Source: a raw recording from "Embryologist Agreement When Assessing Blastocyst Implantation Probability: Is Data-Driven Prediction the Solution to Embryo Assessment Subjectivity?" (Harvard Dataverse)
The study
Embryologists and a computer model graded such videos for probability of implantation, and three embryologists also scored embryo morphology. The aim was to examine how far assessors agree. This embryo's grades and outcome are not given.

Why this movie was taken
It is one recording of the collection, not chosen for any event. It shows one living human IVF embryo in a round culture microwell of a time-lapse incubator (EmbryoScope-type, inferred). Grey is label-free transmitted light at one focal plane, so out-of-focus parts are unclear; there is no fluorescent marker. The large ring is the well wall. There are 556 frames, about 15 min apart, from 0.3 h to 139.4 h on the instrument's clock (zero inferred to be insemination): frame 100 = 25.1 h, 300 = 75.3 h, 500 = 125.4 h. No treatment is recorded; insemination method, culture conditions and pixel size are unknown. The video was compressed, shrunk to 360 px, with corner labels blanked and no registration. Abrupt whole-field shifts in position, focus or brightness are probably instrumental.

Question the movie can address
How does the embryo's appearance change over the recording, and when?

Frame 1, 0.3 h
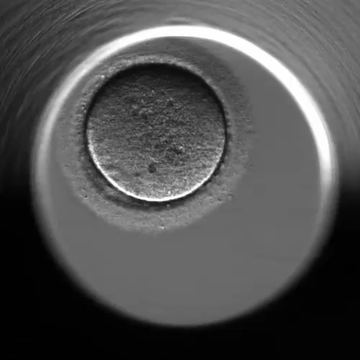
This is a single human egg cell, about 20 minutes past the clock's zero, and it still looks like an undivided oocyte. One smooth, round plasma membrane encloses finely granular cytoplasm packed with maternal organelles, mRNA and protein. The thick pale coat around it is the zona pellucida, a glycoprotein shell that holds the blastomeres together until hatching. The cell nearly fills this shell, so the perivitelline space is narrow. No cumulus cells surround it; if the clock does start at insemination, such early stripping suggests sperm injection, though that is a guess.

I see no pronuclei and no clear polar body, though either could lie outside this focal plane. The small dark spot in the cytoplasm may be an inclusion or vacuole; it is not evidence of a nucleus.

In human embryos generally, sperm-triggered calcium oscillations restart meiosis, a second polar body is extruded within hours, and pronuclei form and later break down before first cleavage near one day. Early divisions run on maternal stores, with major genome activation around the four- to eight-cell stage, then compaction and blastocyst formation by about day five. The recording tests whether, and when, this egg passes those milestones.

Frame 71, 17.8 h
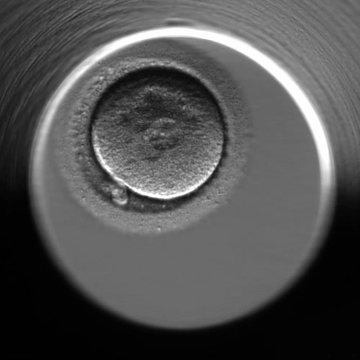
The egg has activated and become a zygote. By about 2 h a small body sits in the perivitelline space, where none was in view at 0.3 h, and it soon lies against a locally flattened stretch of membrane. The timing and flattening fit second polar body extrusion, which ends meiosis II, although an earlier polar body moving into focus could contribute.

A faint granular patch marks the forming pronuclei on the polar body side from about 7 h. By 9.3–10.8 h it has resolved into two overlapping rounded outlines holding small granules, probably nucleolar precursor bodies. One of them is larger and sharper from 12.1 h, while the other is only dimly in focus beside it. Both are distinguishable again by 14.8 h, and by 17.8 h the nuclear region is near the cell centre. In zygotes generally, microtubules and dynein draw the pronuclei together and inward. Overlap prevents a firm count, so normal two-pronuclear fertilization is likely but unproven.

The cell has also shrunk slightly, widening the perivitelline space. Nuclear outlines persist, faintly, at 17.8 h, so the zygote has probably not yet entered its first mitosis; DNA replication is likely under way or finished.

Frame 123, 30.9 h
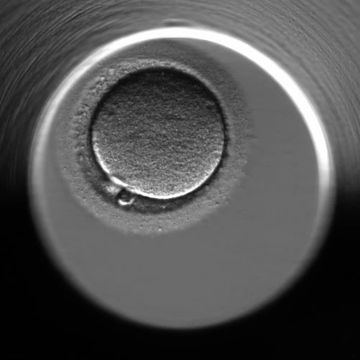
The zygote has now broken down its pronuclei and entered its first mitosis. The pronuclei stay pressed together near the cell centre for hours. By 26.6 h at least two adjoining outlines are distinguishable, with bright granules near their contact, probably nucleolar precursor bodies. This strengthens the two-pronucleus reading, though overlap still leaves room for an extra one. Outlines and granules persist at 28.6 h, only a blurred patch remains about 15 min later, and by 29.1 h nothing is left, while the plasma membrane stays sharp, so a focus shift is an unlikely explanation. CDK1–cyclin B normally drives this step by disassembling the lamina and condensing chromosomes. Breakdown is late: in one time-lapse series, embryos that became transferred blastocysts lost their pronuclei at 24.8 ± 2.6 h [PMC4074839].

Beforehand, the cytoplasm reorganised: the boundary of its inner granular zone, visible at 17.8 h, moved outward and was nearly at the cortex by 28.6 h, probably as organelles redistributed. By 30.9 h the cytoplasm has been uniform for almost 2 h, presumably hiding a completed spindle. The cell is still round, with no cleavage furrow. The polar body material has shifted or changed shape.

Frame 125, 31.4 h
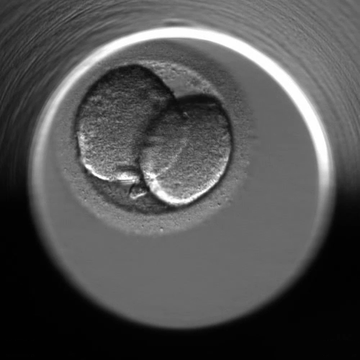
The zygote has completed its first visible cleavage, and the embryo now has two blastomeres. The cell was round at 30.9 h. By 31.1 h it had elongated, with flattened flanks, as expected when an anaphase spindle pushes its poles apart and the equatorial cortex begins to tighten. By 31.4 h two rounded cells overlap, with a cleft between them. In animal cells generally, spindle signals activate RhoA at the equator, driving an actomyosin ring that pinches the cell. The final midbody cut cannot be resolved here.

The cleft opens beside the polar body, consistent with a division plane passing near the animal pole. The blastomeres look similar in size, but their overlap prevents comparing volumes. No nuclei are visible yet; they are probably still re-forming.

Mitosis itself kept a normal pace: about 2.3 h separates pronuclear loss from two cells, close to the 2–3 h usual in human zygotes. Cleavage is nevertheless about 4 h later than the 27.2 ± 3.6 h reported for transferred blastocysts [PMC4074839], so the delay arose earlier, at or before pronuclear breakdown.

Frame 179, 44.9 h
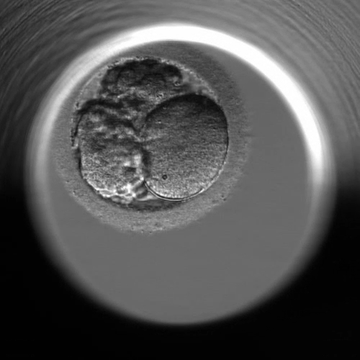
The blastomere that looked larger is cleaving with violent blebbing, while its sister stays intact. Both were still whole at 44.2 h. By 44.4 h the affected cell's surface ruffles, by about 44.7 h a deep cleft indents it, and by 44.9 h two masses lie in its place, a dark scalloped one under the zona and a lumpy one below, with small membrane-bound pieces around them.

About 13 h after first cleavage, this fits a second mitosis, somewhat slow against the roughly 10 h average for human two-cell stages [PMC4074839]. The cleft splitting the cell as it ruffles favours cytokinesis over lysis. Probably, actomyosin contractility raises internal pressure and tears membrane from cortex, producing blebs; some may pinch off as fragments. An abnormal multiway division remains possible, so I would not count daughters yet.

Before this, the blastomeres flattened together by 33.6 h, when a faint nucleus-like outline appeared in the affected cell, then partly rounded apart during a quiet interphase. The sister is now round and uniform, with no nucleus visible, perhaps nearing or in mitosis itself.

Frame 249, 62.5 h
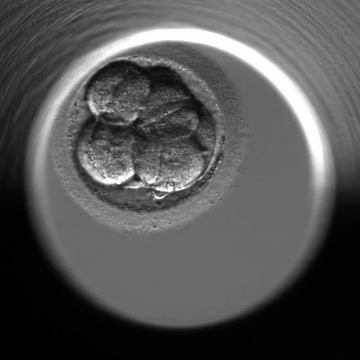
The embryo has completed its second round of cleavage and most or all of its third. The ruffled blastomere smooths into rounded daughters within about half an hour. Its sister cleaves next, by 45.4–45.6 h, and passes through its own brief burst of ruffling before it too is smooth by about 47 h. Transient blebbing in both cells points to forceful cytokinesis rather than damage to one. The blebs were probably mostly retracted, although small bodies remain in the perivitelline space. There are probably four cells, one of them out of focus.

From 50.7 to 56.7 h the blastomeres change little, consistent with an interphase of DNA replication, and they round up around 57 h. The uppermost cell divides by 59.0 h, a large neighbour by 59.7 h and the other by about 61 h. By 62.5 h I estimate seven or eight cells, but overlap prevents a firm count.

About 14–15 h separates the two rounds, close to the 14.4 h average reported [PMC4074839]. The third round runs quickly, so eight cells, if present, would be close to the usual time. The cells shrink because cleavage adds no growth. Boundaries remain distinct, so compaction has not begun. Genome activation is expected around now but is invisible here.

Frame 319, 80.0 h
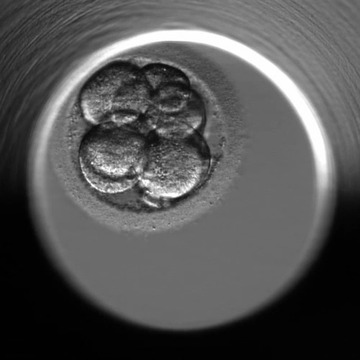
The embryo spends most of this interval in a slow phase at roughly the eight-cell stage, with no clear wave of division. From 62.5 to 68.2 h its blastomeres mainly settle against one another, consistent with the longer interphases expected around major genome activation.

Activity then resumes unevenly. At about 71.1 h the blastomere nearest the small perivitelline bodies abruptly loses its single outline and shows several curved contours, but within about 1.5 h a smooth, round cell occupies that place again, so repacking, blebbing or an incomplete cleavage are all possible. By 77.0 h another blastomere stands out as a sharply outlined sphere, rounding for mitosis as its cortex stiffens. It ruffles at 78.0–78.3 h, and smaller rounded cells take its place by about 79 h, so a fourth-round division has very likely begun, again with transient blebbing.

Two large neighbours persist, and one shows a double contour that may be a second cell behind it. Clefts remain deep and individual outlines clear, so E-cadherin adhesion and cortical tension have not yet produced visible compaction.

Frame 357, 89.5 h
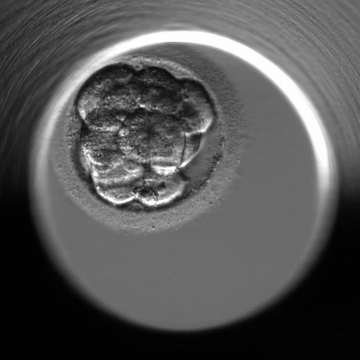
The embryo finishes most of its fourth cleavage round and then begins to compact. The two large blastomeres are still whole at 80.0 h, but by 81.5 h smaller overlapping cells occupy both places, so they divided almost together. The total is probably somewhere between 12 and 16, although overlap prevents a count.

From 83.3 to 86.3 h the daughters repack, one bulging into the perivitelline space and others spreading around the small bodies, which may be overlapped rather than engulfed. By 88.0–89.5 h central boundaries are blurring and contacts look broader and flatter, while outer membranes stay sharp, so defocus alone is unlikely. In human embryos, compaction is driven mainly by actomyosin tension at cell–medium surfaces, with E-cadherin anchoring the contacts. It prepares the outer cells to polarise and seal as trophectoderm.

Compaction is only partial: the periphery remains lobed, with clefts and a wedge-shaped cell beside the open perivitelline space. Whether every cell joins is undecided.

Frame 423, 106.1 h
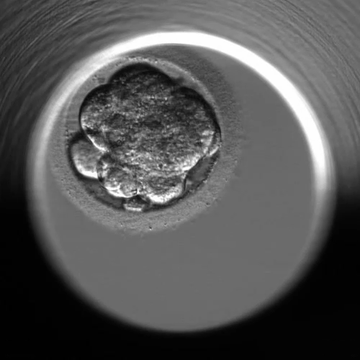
The embryo has compacted into a morula, but only in part: several cells or large fragments remain outside the mass. From 89.5 to 95.0 h the central boundaries fade and the contour smooths, as expected when tension rises at free surfaces and contacts widen. From about 96.2 h a large smooth cell rounds out of the mass, and by 97.8 h it stands beside a tight, nearly round core, behind a deep cleft, with several smaller bodies nearby. Rounding out like this fits entry into mitosis, which weakens its contacts.

The large cell divides at about 98.0 h: its surface breaks into several rounded profiles within 15 min, while the core barely moves, so rolling of the embryo is an unlikely explanation. Its products and the neighbouring small cells stay outside the core for hours. The mass is broader and lobed by 106.1 h, probably having drawn in some of them, while rounded cells and fragments remain outside. In other human embryos, cells excluded from the blastocyst often had lost part of their genome after abnormal mitosis [PMC5575028], but that cannot be judged here.

A pale central patch at 100.6 h does not persist, so I see no convincing blastocoel. Blastulation commonly begins around 100 h, so this embryo appears somewhat late.

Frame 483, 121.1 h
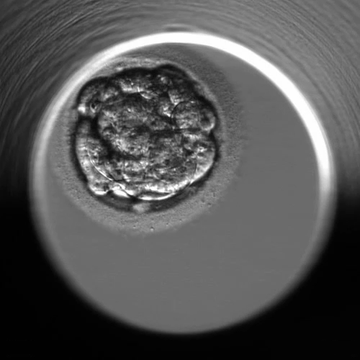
The embryo first tightens its compaction, then loses that smooth architecture within about 1.5 h. Between 106.1 and 116.1 h the mass broadens and its clefts shallow. The large excluded cell flattens to a crescent by 113.6 h and is no longer distinct at 116.1 h. It was probably drawn in by adhesion and cortical tension, or carried out of view, since another rounded body emerges beside the mass by 117.6 h.

At 118.6 h the morula is nearly spherical, with no visible cavity. By 119.6 h a sharp line separates a granular layer of cells along one flank from the core; a dark cleft widens along that line by 120.1–120.6 h, and by 121.1 h clefts and lobed cells surround a rounded core. The crescent beside the core is therefore cellular at first, not simply fluid. This could be partial decompaction, with flank cells peeling away, or the first fluid opening between outer and inner cells, because trophectoderm normally pumps in sodium and draws water after it. The outer contour stays nearly round while the cleft first opens, which fits early cavitation, but the cleft seems to reach the surface beside the excluded body, which fits peeling. Neither sustained expansion nor zona thinning is evident, so blastocyst formation remains unproven and late.

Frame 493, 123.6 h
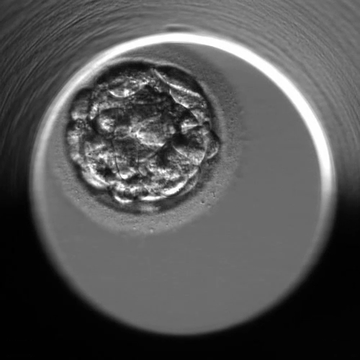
The embryo keeps remodelling quickly rather than settling into either a tight morula or an expanded blastocyst. The smooth crescent beside the core lasts to about 121.9 h, but by 122.4 h a narrower gap and small rounded bodies occupy its place, so if it was fluid, it did not grow there into a stable cavity. From 122.9 to 123.6 h long, thin curved profiles appear beneath the zona on the opposite side from the polar body, and the rounded core gives way to several lobes around a paler patch.

This fits outer cells flattening as early trophectoderm, perhaps sealing over small fluid pockets. In mouse embryos, pumped fluid first opens many microlumens between cells, which later merge into one cavity. Continued decompaction or rolling of the embryo could look similar. The outline is slightly broader, but the zona has not clearly thinned, and rounded cells or fragments remain excluded. I lean modestly toward early cavitation; lasting expansion would be the test.

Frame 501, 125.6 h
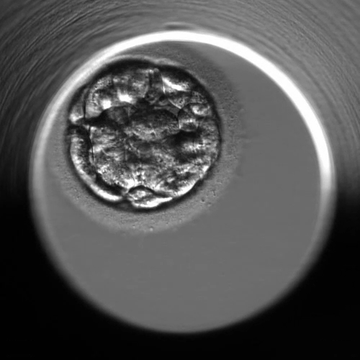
The embryo swells to fill its zona, which strengthens the case for early cavitation. At 123.6 h its edge is scalloped, with perivitelline space open beneath it. By 124.4 h a rounded lobe stands out in the core and a long, smooth crescent has formed beneath the zona; from 124.6 h a cleft separates that crescent from the inner cells. By 125.4–125.6 h the outline is nearly circular, most of the gap has closed, and paler pockets lie between arched cells and a darker central group.

Probably, outer cells are stretching as early trophectoderm while Na⁺/K⁺-ATPase draws ions, and water through aquaporins, into sealed spaces. Tight junctions would hold that fluid in, but neither can be seen here. Spreading of decompacted cells or rolling could contribute, and the crescent may still be an excluded cell.

There is no single clear cavity, distinct inner cell mass or obvious zona thinning, so this is at most an early blastocyst. A small lens-shaped body remains pressed against the zona, probably a fragment or excluded cell.

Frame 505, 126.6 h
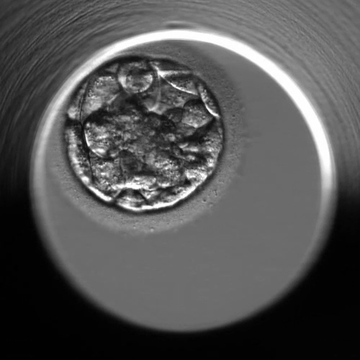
The embryo keeps expanding as its outer cells stretch, which further supports early cavitation. From 125.6 to 126.6 h its outline widens by a few percent. On the side away from the crescent, angular profiles become two thin, smoothly arched plates under the zona by 126.4–126.6 h, as expected of trophectoderm flattening over accumulating fluid. Smooth, pale compartments separated by fine partitions now border the darker core. They could be several small fluid pockets not yet merged, although broad, thinly spread cells would look similar.

One outer cell, indistinct at 125.6 h, becomes a sharply outlined sphere by 126.6 h while its neighbours flatten. It may be rounding for mitosis or losing adhesion; a fluid-filled vesicle is also possible, and no division is visible. The core simultaneously gains a smooth, convex edge beside the crescent, probably reflecting pocket growth or changing cell contacts.

The core is not yet a convincing inner cell mass, and the lens-shaped body remains pressed against the zona, now broader and arched.

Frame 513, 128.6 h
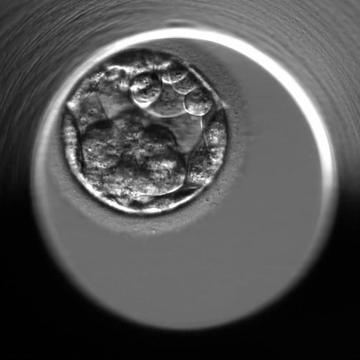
The embryo now opens a probable blastocoel, the strongest evidence so far that it has become an early blastocyst. Between 126.9 and 127.4 h a smooth, pale space appears between the core and the outer cells. By 128.6 h it is wider and crossed by thin partitions, probably fluid pockets merging as stretched contacts give way. The embryo's diameter grows about 5%, roughly 15% in volume if it stays spherical, and the zona is thinner, consistent with outward fluid pressure.

The core sits to one side, and the deep cleft between its lobes, plain at 127.9 h, shallows to a surface notch by 128.4–128.6 h as they join into one broad mass. This could be a forming inner cell mass, although overlying trophectoderm may contribute.

A sharp sphere stands out at the cavity's edge from 127.4 h. If it is the earlier rounded cell, two hours without division weakens my mitosis reading and favours poor adhesion or a vesicle. Nearby, smaller convex profiles replace an arched plate, possibly through division or retraction. The lens-shaped body flattens until it is no longer distinct, probably compressed against the zona.

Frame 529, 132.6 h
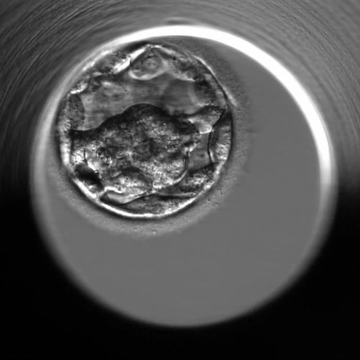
The embryo consolidates its fluid spaces into one main cavity, so I now call it a blastocyst, though a late one. At 129.4–129.9 h a thin partition still crosses the space; by 131.4 h it is gone, and by 131.9–132.6 h the cavity spans most of the embryo above the core. Its diameter grows about another 6% and the zona thins slightly, as continued ion and water transport across a sealed trophectoderm would produce.

The sharp sphere hangs from the outer layer by a neck at 129.9 h, shifts sideways by 130.6 h and is gone by 131.4 h. A second sphere becomes an angular cell bridging core and wall. Both probably spread back into the epithelium, though the first could have burst or left focus; no division is visible. Outer cells now form a thinner lining, one with a nucleus-like outline.

The core broadens against one side, strengthening the inner cell mass reading, but overlying trophectoderm still obscures its true size. A small pocket remains beside it.

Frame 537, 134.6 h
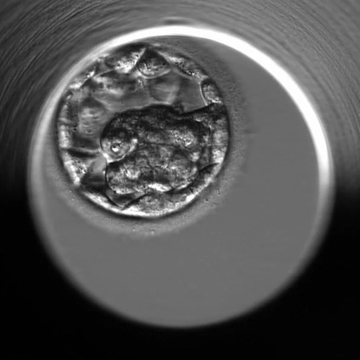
The blastocyst suddenly loses fluid in a partial contraction, then begins to refill, while its probable inner cell mass gathers toward one wall. Up to 133.4 h it is still growing slowly. About 15 min later its diameter has dropped by about 6%, roughly 17–18% in volume if it stays spherical, and the zona has recoiled and thickened. By 134.6 h it has regained about 60% of the lost diameter. Such a quick loss suggests a leak through trophectoderm junctions, perhaps helped by contractility, and the steady recovery suggests that it resealed and ion pumping continued; neither is visible directly.

The core peels free just before the contraction. At 132.9 h it still reaches the outer layer on the side away from the small pocket; by 133.4 h that edge has rounded free. The opposite pocket shrinks as the embryo contracts and is no longer distinct by 133.9 h, as the former bridging cell joins the core in a broad arm to the wall.

A cleft deepens on the freed side, and above it a rounded cell holding a refractile spot becomes clear by 134.4 h. It could be a vacuolated or dying cell, or one merely coming into focus. Several lining cells bulge into the cavity, with thin strands still crossing to the core, so the trophectoderm is not yet uniformly flattened.

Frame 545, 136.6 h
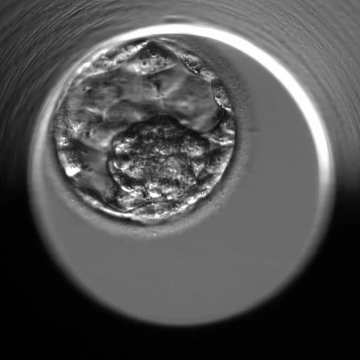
The blastocyst keeps refilling and outgrows its size before the contraction, while its probable inner cell mass compacts into one rounded cluster. Its diameter grows about 5–6%, or roughly 15–20% in volume if it stays spherical, passing its earlier maximum by about 135.4 h, so fluid again enters faster than it leaks. The growth pauses briefly just before 136 h. The lining stretches accordingly: the trophectoderm cell that bulged farthest into the cavity at 134.9 h is a low wedge by 136.6 h.

The core's two lobes lose their cleft between 135.4 and 136.4 h, leaving a more compact mass with a nearly continuous edge. Its broad arm to the wall also recedes as the cavity extends down beside it by 136.6 h. Adhesion and cortical tension probably draw inner cells together while fluid pressure and wall stretching peel contacts apart; slight rolling could contribute.

The rounded cell with the refractile spot is no longer distinct by 135.4 h. A small vesicle appears beside the core at 135.9 h and touches its edge at 136.4 h. This could be a bleb, fragment or dying-cell remnant, but I cannot link it to that cell.

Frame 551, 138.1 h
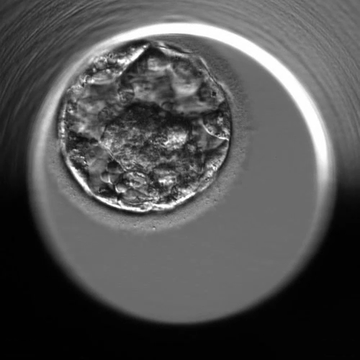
The blastocyst abruptly loses fluid for a second time, about 4 h after the first, then begins to refill. Its outline changes little until 137.1 h, then shrinks about 7% in diameter by 137.4 h, roughly 20% in volume if it stays spherical. The zona recoils and looks thicker as pressure falls. Losses below half the volume are usually classed as contractions rather than collapses [PMC6993169]. Such fast loss suggests a leak, probably where trophectoderm junctions opened under tension or during a division, with contractility helping to expel fluid; neither trigger is visible. Both losses began at or close to the largest size reached so far, which fits a tension-sensitive leak. Relieved of stretch, some lining cells become plumper and crowd into the cavity.

By 138.1 h the diameter has recovered about 2–3%, and the wall on the side away from the freed core edge is thin again, suggesting the leak resealed and ion pumping continues.

The probable inner cell mass remains, but its outline blurs as other cells overlap it. Thin strands tether it to the wall, and several rounded vesicles accumulate beside it from 137.6 h. These could be blebs, small fluid pockets or dying-cell remnants.

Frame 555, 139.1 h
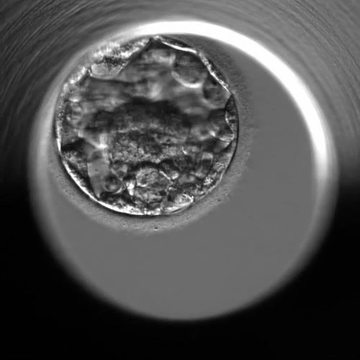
The blastocyst refills steadily and regains roughly its pre-collapse size, so the leak must have largely resealed. From 138.1 to 139.1 h its diameter grows about 5–6%, or roughly 15–20% in volume if it stays spherical, and the zona thins again. Restored trophectoderm junctions probably let ion transport and the water that follows outpace leakage. No cell has breached the zona.

The lining stretches unevenly: much of the wall stays thin while smooth, convex cells still bulge into the cavity.

The probable inner cell mass becomes broader and flatter, and a clear compartment lengthens beside its freed edge. Fluid pressure and tethers to the wall may be reshaping it, though blurring suggests some rolling or focus drift. At its base a rounded, granular cell becomes distinct by 138.6 h, with a bright spherule at its margin; neither division nor death is demonstrated. The vesicle cluster gives way by 138.4 h to one larger vesicle that fades by 139.1 h, fitting merging pockets or blebs, or movement out of focus.

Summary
A single human egg becomes a late blastocyst by cleaving maternal cytoplasm without growth, tightening its cell contacts, then probably pumping fluid across a sealed outer epithelium. Two overlapping pronuclear outlines are visible by 9.3–10.8 h and vanish between 28.6 and 29.1 h. The zygote cleaves at 31.1–31.4 h, a normal interval after a late pronuclear breakdown. A second round, with heavy but brief blebbing in both blastomeres, runs from 44.4 to about 45.6 h and probably gives four cells; a third, from about 59 to 61 h, gives seven or eight. After a slow phase, a fourth round starts by about 78 h, and two large blastomeres divide together by 81.5 h.

Compaction starts around 88–89.5 h but leaves cells or fragments outside the mass, where one large cell divides at about 98 h. The nearly spherical morula of 118.6 h begins to separate into layers by 119.6 h. The embryo then swells, shows a probable cavity by 127.4–128.6 h and has one main cavity by 131.4–132.6 h. The blastocyst contracts abruptly twice, at 133.4–133.6 h and 137.1–137.4 h. It refills both times and ends still inside a thinned zona.

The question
The movie answers this partly: clearly for the order of large changes, less so for cell numbers and the start of cavitation. The undivided egg (0.3 h), multicell cleavage stage (62.5 h), irregular multicellular mass (121.1 h) and cavitated blastocyst (132.6 and 139.1 h) are plain in the frames shown above. Intervening frames bracket pronuclear loss (28.6–29.1 h), first cleavage (31.1–31.4 h), compaction (88–97.8 h) and the two contractions. Cavitation can only be placed between about 119.6 and 127.4 h. One focal plane and overlapping cells prevent firm counts, proof of two pronuclei and a sure inner cell mass. Grade and implantation cannot be inferred.

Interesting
1. Both blastomeres of the two-cell embryo bleb violently as they cleave, the second about an hour after the first, and each smooths again within about 1.5 h or less. A fourth-round division at 78 h also ruffles. This may be ordinary pressure release during forceful cytokinesis, or excess cortical contractility. I am confident of the disruption and recovery, but not of the cause. Live actin and chromosome imaging in donated research embryos, with single-cell sequencing of daughters and fragments, would test this.

2. Some cells or fragments stay outside the compacting mass (97.8–106.1 h). One large cell rounds out of it and divides there, and an excluded cell later flattens and disappears from view. Exclusion may remove abnormal cells, or merely reflect mitotic rounding and weak adhesion or tension. I am fairly confident of exclusion, but not of later incorporation. Three-dimensional tracking with nuclear labels, then sequencing of excluded and included cells, would separate these.

3. The blastocyst twice loses roughly 17–20% of its estimated volume within about 15 min, near 133.5 and 137.2 h, and refills over roughly 1.5–2 h each time, exceeding its earlier size after the first. A tension-sensitive trophectoderm leak that reseals is likely; its trigger is unknown. I am confident of the shrinkage, less so of the mechanism. Tracer dyes, junction imaging and inhibition of Na⁺/K⁺-ATPase or myosin would test leak, pumping and contraction.

